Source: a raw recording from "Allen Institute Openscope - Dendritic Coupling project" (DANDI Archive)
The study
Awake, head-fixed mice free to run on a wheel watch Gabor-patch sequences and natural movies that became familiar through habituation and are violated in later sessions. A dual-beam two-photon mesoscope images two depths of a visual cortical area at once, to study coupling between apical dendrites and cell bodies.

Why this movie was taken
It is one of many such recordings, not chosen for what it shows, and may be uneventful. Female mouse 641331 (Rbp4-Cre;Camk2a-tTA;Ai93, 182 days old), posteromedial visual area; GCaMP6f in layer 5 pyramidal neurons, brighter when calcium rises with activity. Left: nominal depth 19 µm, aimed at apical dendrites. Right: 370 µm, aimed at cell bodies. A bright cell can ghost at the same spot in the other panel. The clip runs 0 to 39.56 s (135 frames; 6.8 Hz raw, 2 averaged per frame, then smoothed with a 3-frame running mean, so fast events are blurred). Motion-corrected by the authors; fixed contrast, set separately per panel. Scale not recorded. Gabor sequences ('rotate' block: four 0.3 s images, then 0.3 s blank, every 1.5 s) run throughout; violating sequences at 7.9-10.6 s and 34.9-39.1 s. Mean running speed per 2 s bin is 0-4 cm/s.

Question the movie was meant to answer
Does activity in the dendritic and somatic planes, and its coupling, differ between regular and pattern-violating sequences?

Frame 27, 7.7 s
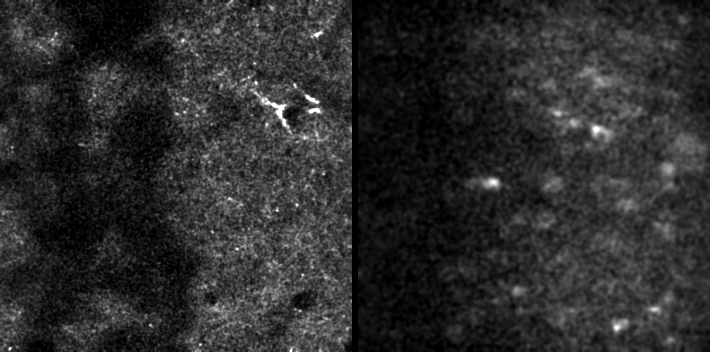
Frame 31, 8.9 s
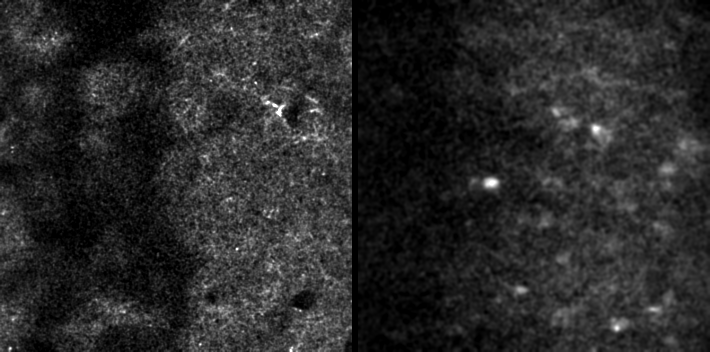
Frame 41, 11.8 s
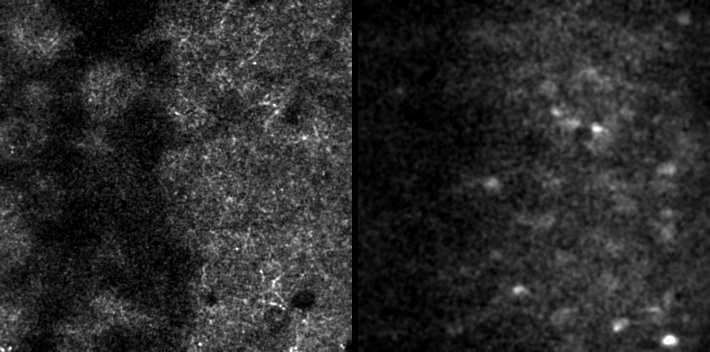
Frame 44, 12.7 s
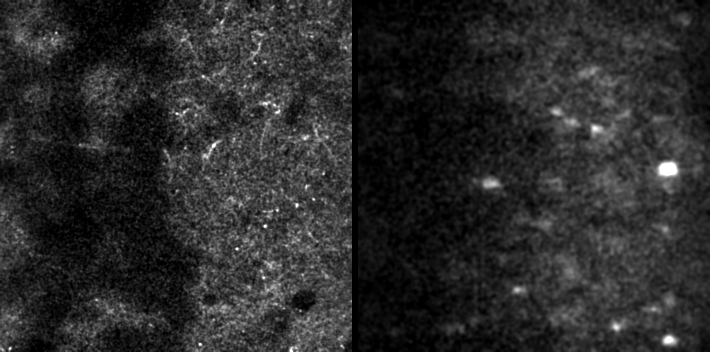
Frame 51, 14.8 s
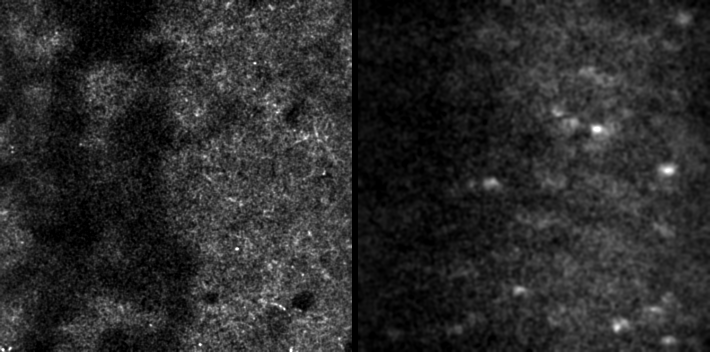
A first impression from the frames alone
One apical tuft switches on as a unit three times, each time with the same hazy deep profile. Frames show the same branch point and segments on both sides of the vessel gap lighting together at 6.8-8.9 s, about 35-36.6 s and 39.3-39.6 s, with almost nothing between. The hazy deep profile brightens each time (7.7, 36.0, 39.6 s), is otherwise nearly silent, and outlasts the two complete events by about 1 s. The summary gives r = 0.92-0.97 among branches and r = 0.72 between tuft and profile. A ghost would sit at the tuft's own position and end with it, and this profile does neither. Known: in V1 layer 5, nearly all tuft events are also seen in the soma, whose calcium is slower (PMC6974354). Inference: this is a tuft and its own out-of-focus soma in a higher visual area. With three events and no visible trunk, the pairing is a candidate only.

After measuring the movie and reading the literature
One dendrite tuft and its probable cell body
In one mouse's higher visual area, the branches of one surface dendrite tree lit up together three times in 40 seconds, and each time one blurred spot about 350 micrometres deeper lit up and faded more slowly, which may be that tree's own cell body, although the connection between them was not traced.

The decisive test, tracing the arbor's trunk down to a cell body, cannot be run on these data, and the cross-day test gave no support. What follows is one candidate pair in one mouse.

A branched arbor beside a vessel gap in the shallow plane switches on as a unit three times, at about 6.5-9 s, 34.3-37 s and 38.5 s to the cut-off end. Its five segments follow the pooled trace at r = 0.88-0.995, and it stays within 1.6 quiet standard deviations otherwise. That is how a tuft-wide calcium event in one neuron looks; single ownership is inferred.

One broad spot at the deep plane's right edge rises in 3 of 3 events. Of 61 deep regions it alone joins both complete events. It rises 0.1-0.45 s later and falls 1.2-1.6 s later (two events). The match does not depend on any one event (r = 0.77-0.83), nor on the running mean (every third frame, r = 0.78-0.81), but vanishes when all three are removed (r = -0.03): it rests wholly on three events. The third is truncated and weak, 2.2 robust standard deviations by the strictest measure, and another deep region shares the first.

Crosstalk is real: the arbor casts a faint ghost at its own position in the deep panel, which the first reader missed. The paired spot lies about 68 pixels away, has no shallow source there and decays more slowly. Motion is negligible. Averaging blurs onsets by about a frame, so sub-frame lags mean little, but it cannot make two distant places share three events. The 40 s excerpt limits the count.

I confirm the observation and favour a tuft with its own soma or trunk, at 0.7. Chance or shared drive between two neurons is the main rival, at 0.22.

In two other movies of this mouse the registered arbor shows no coherent event, and may be out of plane. In rec_15984298 a deep cell near the registered spot fired without it: a somatic event that failed to reach the tuft, a different cell, or a focal shift. That movie holds another arbor-cell pair, r = 0.81, or 0.88 at one frame's lag, against 0.25 for shifts. Candidates in the other animals were not reliable.

The events do not track violations: two of three begin before the violating block.

No source paper was found. PMC6974354 already reports tuft-wide events almost always shared with a slower soma in V1 layer 5. What is left as new is one untraced example in PM, seen in simultaneous planes.

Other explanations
1. Two neurons coactive by chance or shared drive (0.22). For: three events, no trunk, one deep region also joins event one, and on day 166 a nearby deep cell fires alone. Against: deep events are rare (38 of 61 regions have none above 5 sd), 3 of 3 match, and shifted traces reach only 0.65 against 0.85. The 61 regions and shifts cannot exclude a shared drive.
2. Crosstalk from the shallow plane (0.03). For: crosstalk is real here, with a tuft ghost at (280,109). Against: the paired spot is displaced, lacks a shallow source at its position and decays more slowly.
3. Out-of-focus trunk or basal dendrites of the same neuron, not its soma. Not excluded; included in the 0.7.
4. Motion, focus, field edge or processing artefact (0.03 or less). Against: shifts 0.12 px or less, stable quiet baseline. The 3-frame running mean cannot create the pairing: every-third-frame r = 0.78-0.81.
5. Response to pattern violation. Not supported: event one begins about 6.5 s, before 7.9 s; event two about 34.2-34.5 s, before 34.9 s, within blur of about one frame; only event three begins inside a violating period. Three events cannot exclude a weak relation.

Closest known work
Nearest: PMC6974354 (opened, passages). Awake mouse V1 layer 5; tuft-wide highly correlated transients, only 1.4% of tuft events lacking a somatic event, slower somatic kinetics, about 40% of somatic events lost before the tuft. Same: whole-tuft events, matched slower deep signal. Differs: V1, GCaMP6s, compartments of identified neurons imaged semi-simultaneously; here PM, GCaMP6f, two fixed planes, no tracing. Left as new: only the area (PM) and simultaneous widely spaced planes, for one untraced pair.
PMC10860604 (opened, passages): same kind of stimuli, V1, compartments in different recordings; cites Beaulieu-Laroche 2019 for strong coupling (not opened).
PMC13537764 (opened, passages): frontal layer 5 tufts and somata; notes that early-bifurcating tufts can split into two independent hemi-trees.
PMC11677229 (abstract only): tuft-wide calcium spikes in barrel cortex layer 5.
PMC7001879 (abstract only): tuft-wide dendritic spikes in barrel cortex.

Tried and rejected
Violation locking: onsets do not fit. Crosstalk as the source of the deep spot: rejected by position and kinetics, although a separate real ghost was found. Motion: rejected. Running-mean artefact: rejected.
Cross-day test: arbor-mask segments do not correlate with one another in the two same-mouse movies (r -0.27 to 0.18). Mask brightness in their mean images is at the 80th and 69th percentiles of displaced masks, against the 97th in quiet frames of this movie, so the arbor may not be in plane or the registration may be off; the test is not decisive.
The second pair in rec_15984298 was checked as a refutation (same arbor, another soma): the registered mask has r = 0.03 with that deep cell, but as registration is imperfect and that arbor lies near the same vessel, this rejection is not complete.
The automated scan of all movies also returned pairs 200-300 px apart, so its counts are not a repeat rate.

